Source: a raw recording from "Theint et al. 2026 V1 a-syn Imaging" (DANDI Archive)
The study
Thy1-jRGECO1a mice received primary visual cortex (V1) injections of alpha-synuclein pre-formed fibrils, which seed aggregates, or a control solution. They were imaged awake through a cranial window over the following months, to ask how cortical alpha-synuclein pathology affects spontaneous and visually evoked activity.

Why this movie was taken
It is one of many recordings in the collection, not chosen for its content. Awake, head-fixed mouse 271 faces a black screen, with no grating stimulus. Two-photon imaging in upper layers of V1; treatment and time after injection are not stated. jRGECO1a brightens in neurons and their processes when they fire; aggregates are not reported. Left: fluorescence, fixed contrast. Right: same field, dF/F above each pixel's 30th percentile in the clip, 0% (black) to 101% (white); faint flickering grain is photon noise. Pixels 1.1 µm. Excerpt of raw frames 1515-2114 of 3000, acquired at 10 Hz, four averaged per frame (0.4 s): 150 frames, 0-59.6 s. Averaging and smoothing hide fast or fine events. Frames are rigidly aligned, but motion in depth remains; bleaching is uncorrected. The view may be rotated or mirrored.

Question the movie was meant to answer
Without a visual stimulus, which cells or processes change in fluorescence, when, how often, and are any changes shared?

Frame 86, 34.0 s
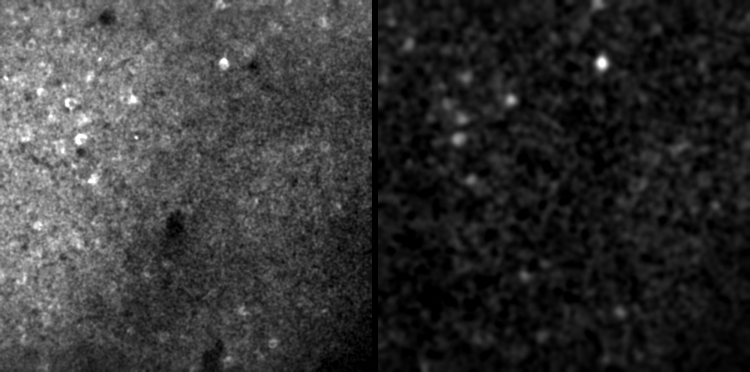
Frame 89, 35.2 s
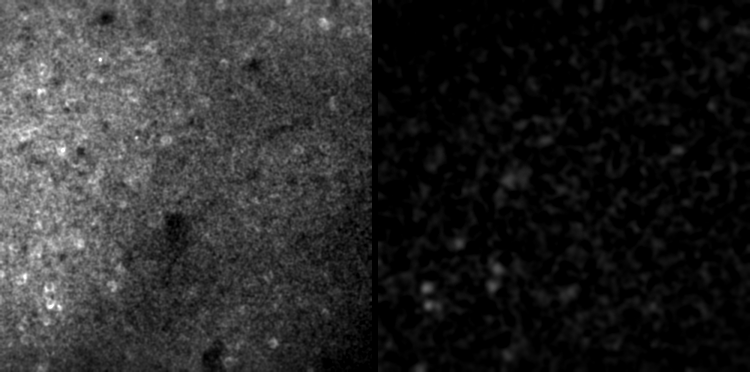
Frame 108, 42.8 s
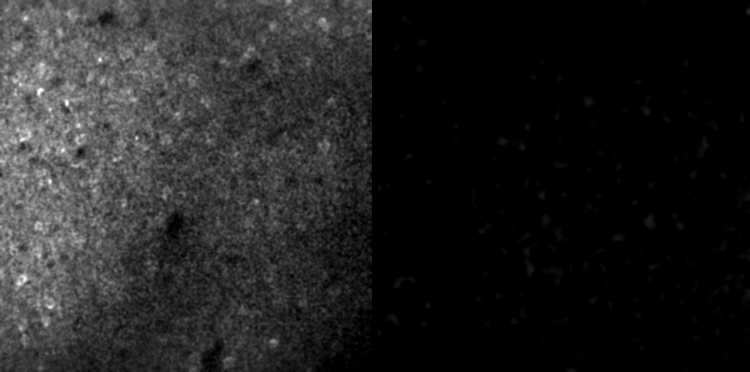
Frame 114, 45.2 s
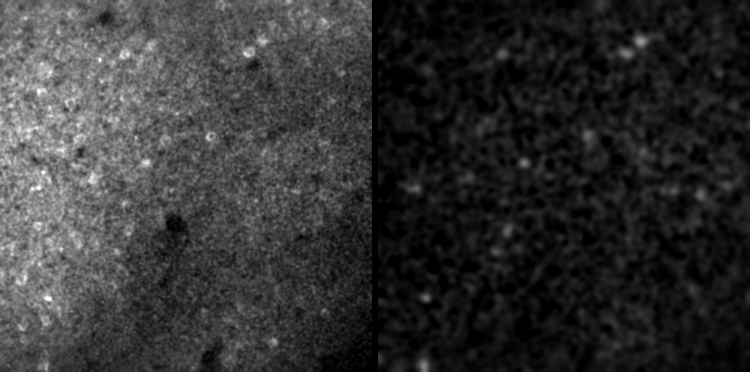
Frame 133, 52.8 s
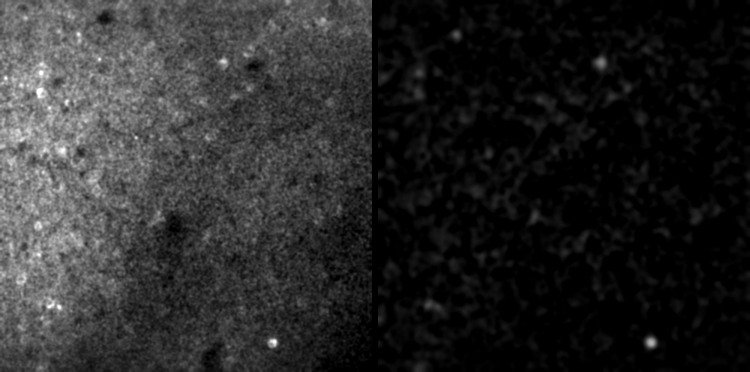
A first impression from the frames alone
The same two distant neurons are co-active at about 28 s and again at 56 s. Seen: the two strongest profiles at 56.0 s lie in the same places as the two clearest ones remaining at 28.8 s. The notes describe both bouts but do not link them. In the sampled frames the edge cell is strong only in these two bouts, with faint rises near 18.8 and 32.0 s. The distant cell also appears alone, more weakly, near 23.6, 34.0 and 49.2 s. At 56.0 s neuropil is low and few other cells are active, so a field-wide drive does not easily explain the pairing. Inference: a small distributed ensemble with a specific shared input could recur, but two coincidences among many cells could be chance.

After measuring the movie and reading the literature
Three scattered neurons repeatedly light up together
In one minute of a mouse facing a blank screen, two visual-cortex neurons about 0.26 mm apart brightened together three times, each time with a third neuron, which resembles an ordinary small co-active group but rests on only three events and chance is not excluded.

What could not be tested, or came out against, first. The full 3000 frames and any running or pupil record are unavailable. The one other movie of the same field, under gratings, did not repeat the grouping (0 of 1; p=0.15). Corrected for about 25,000 pairs, the A-B correlation is not significant over the whole clip (p 0.055-0.265; 0.94 or more if population activity is not removed).

What is seen. Cell A on the crowded left edge and cell B in the dim tissue beyond the vessel, about 262 µm apart, are ring-shaped somata that brighten together at about 28 s and again at 56 s, as the reader said. The sampled stills hid three things. A is not reserved for these bouts: B joins 3 of its 6 bouts at a loose threshold and 3 of 4 at a strict one. A and B also fire together at 19.2-19.6 s, making three joint episodes. A third cell, C, joins 3 of 3, but those are only 3 of C's 8 bouts. During the episodes frame shift is at most 0.3 px, image similarity is typical and only 3-11 of 224 cells are active, so motion, focus and a field-wide drive are poor explanations.

How far from chance? Dropping the first 30 frames makes A-B the top pair in 9 of 9 settings, p 0.01-0.035. But I chose that cut after looking, and removing only the early population event gives p 0.13-0.215. The group test is kinder: at strict threshold A-B-C is the only trio with three joint episodes in the whole clip, and shifted data yield any such trio in 4% of runs; at a looser threshold 51% of runs do. The evidence leans towards a real group without proving it.

The best reading is an ordinary spontaneous ensemble (about 55%), with chance the main rival (about 32%). Such groups, stable and transient, are described in awake mouse V1 (PMC8376248), and correlated distant pairs outnumber those in shifted data in 4 of 4 other movies opened. Only this small example is new.

Cause and mechanism are untested: specific wiring, common drive and arousal cannot be separated. Averaging to 0.4 s may merge separate spikes, and a one-minute excerpt may make coincidence look like recurrence. Treatment is unknown, so no link to alpha-synuclein follows. The source preprint could not be opened.

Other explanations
Chance among many pairs (about 32%). For: whole-clip pair p 0.055-0.265 (0.94-0.985 raw); 33-51% of shifted runs hold some three-episode triple at z>4; only three episodes, and the result depends on which stretch is dropped. Against: at z>5 a triple like this appears in 4% of shifted runs; r 0.38 without the two named bouts. The z>5 threshold was also picked after looking.
Shared arousal or movement drive as the whole cause (about 10%). For: it co-activates scattered V1 cells, and no running, whisking or pupil record is available to exclude it. Against: 3-11 of 224 cells active, neuropil flat; in the 7.2-10 s event A and B do not cross threshold and C does only at frame 24.
Motion, focus or display artefact (<2%). Against: a check checks, ring-shaped somata.
One cell's neurites sampled twice (<2%). Against: separate rings 117-262 µm apart, each also active alone (A and C at all thresholds; B alone only at z<4).

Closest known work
Nearest: PMC8376248 (Long-term stability of cortical ensembles, eLife 2021; opened, passages read): co-active groups of layer 2/3 V1 neurons in awake mice during spontaneous activity, above shuffles, some lasting weeks and some transient in one session. Same: V1 cells recurring together without a stimulus. Differs: 5-min GCaMP sessions, three a day, repeated over weeks, formal ensemble detection, no synuclein model; here one minute of jRGECO1a, three cells, three episodes. What is left as new: only this example.
PMC8643497 (Cortical circuit dysfunction in alpha-synucleinopathy, 2021; opened, passages read): pairwise correlations in S1 after striatal fibrils, raised during whisking but not while stationary. Same: pair correlations against circular shifts in a fibril model. Differs: other area, population averages.
PMC9197391 and PMC4338011: abstracts only, not opened.

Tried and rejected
Frame-shift and focus explanation (rejected). Global neuropil drive (not supported). A D-then-B-then-A order suggested by cell D (x273,y342) at frames 68 and 139: D has zero-lag r of only 0.11-0.14 with A, B and C and is not above z 4 at the frame-49 episode; lags to D were not tested. Replication in gratings: contour-based ROI centres gave z 3.1/6.0/3.7 near frames 84-85, exact centres 1.5/6.7/2.6 at frame 84 and p=0.15; random triples did as well in 24% of draws, so not counted. Persistence of pair correlations from this clip to gratings: r 0.03-0.06. Explanation that the early population event alone hides the pair's significance: rejected, since dropping only that event leaves p at 0.13-0.215. Projection, averaging, excerpting: this is a single plane, not a projection; averaging four frames (0.4 s) plus indicator decay can merge spikes up to about a second apart into one joint bout, so co-activity is shown only at 0.4 s resolution. The 60 s excerpt, a fifth of the recording, could by itself make a coincidence look recurrent. The 30th-percentile baseline and 2.8 px smoothing of the right panel did not create it: my traces come from the left panel.

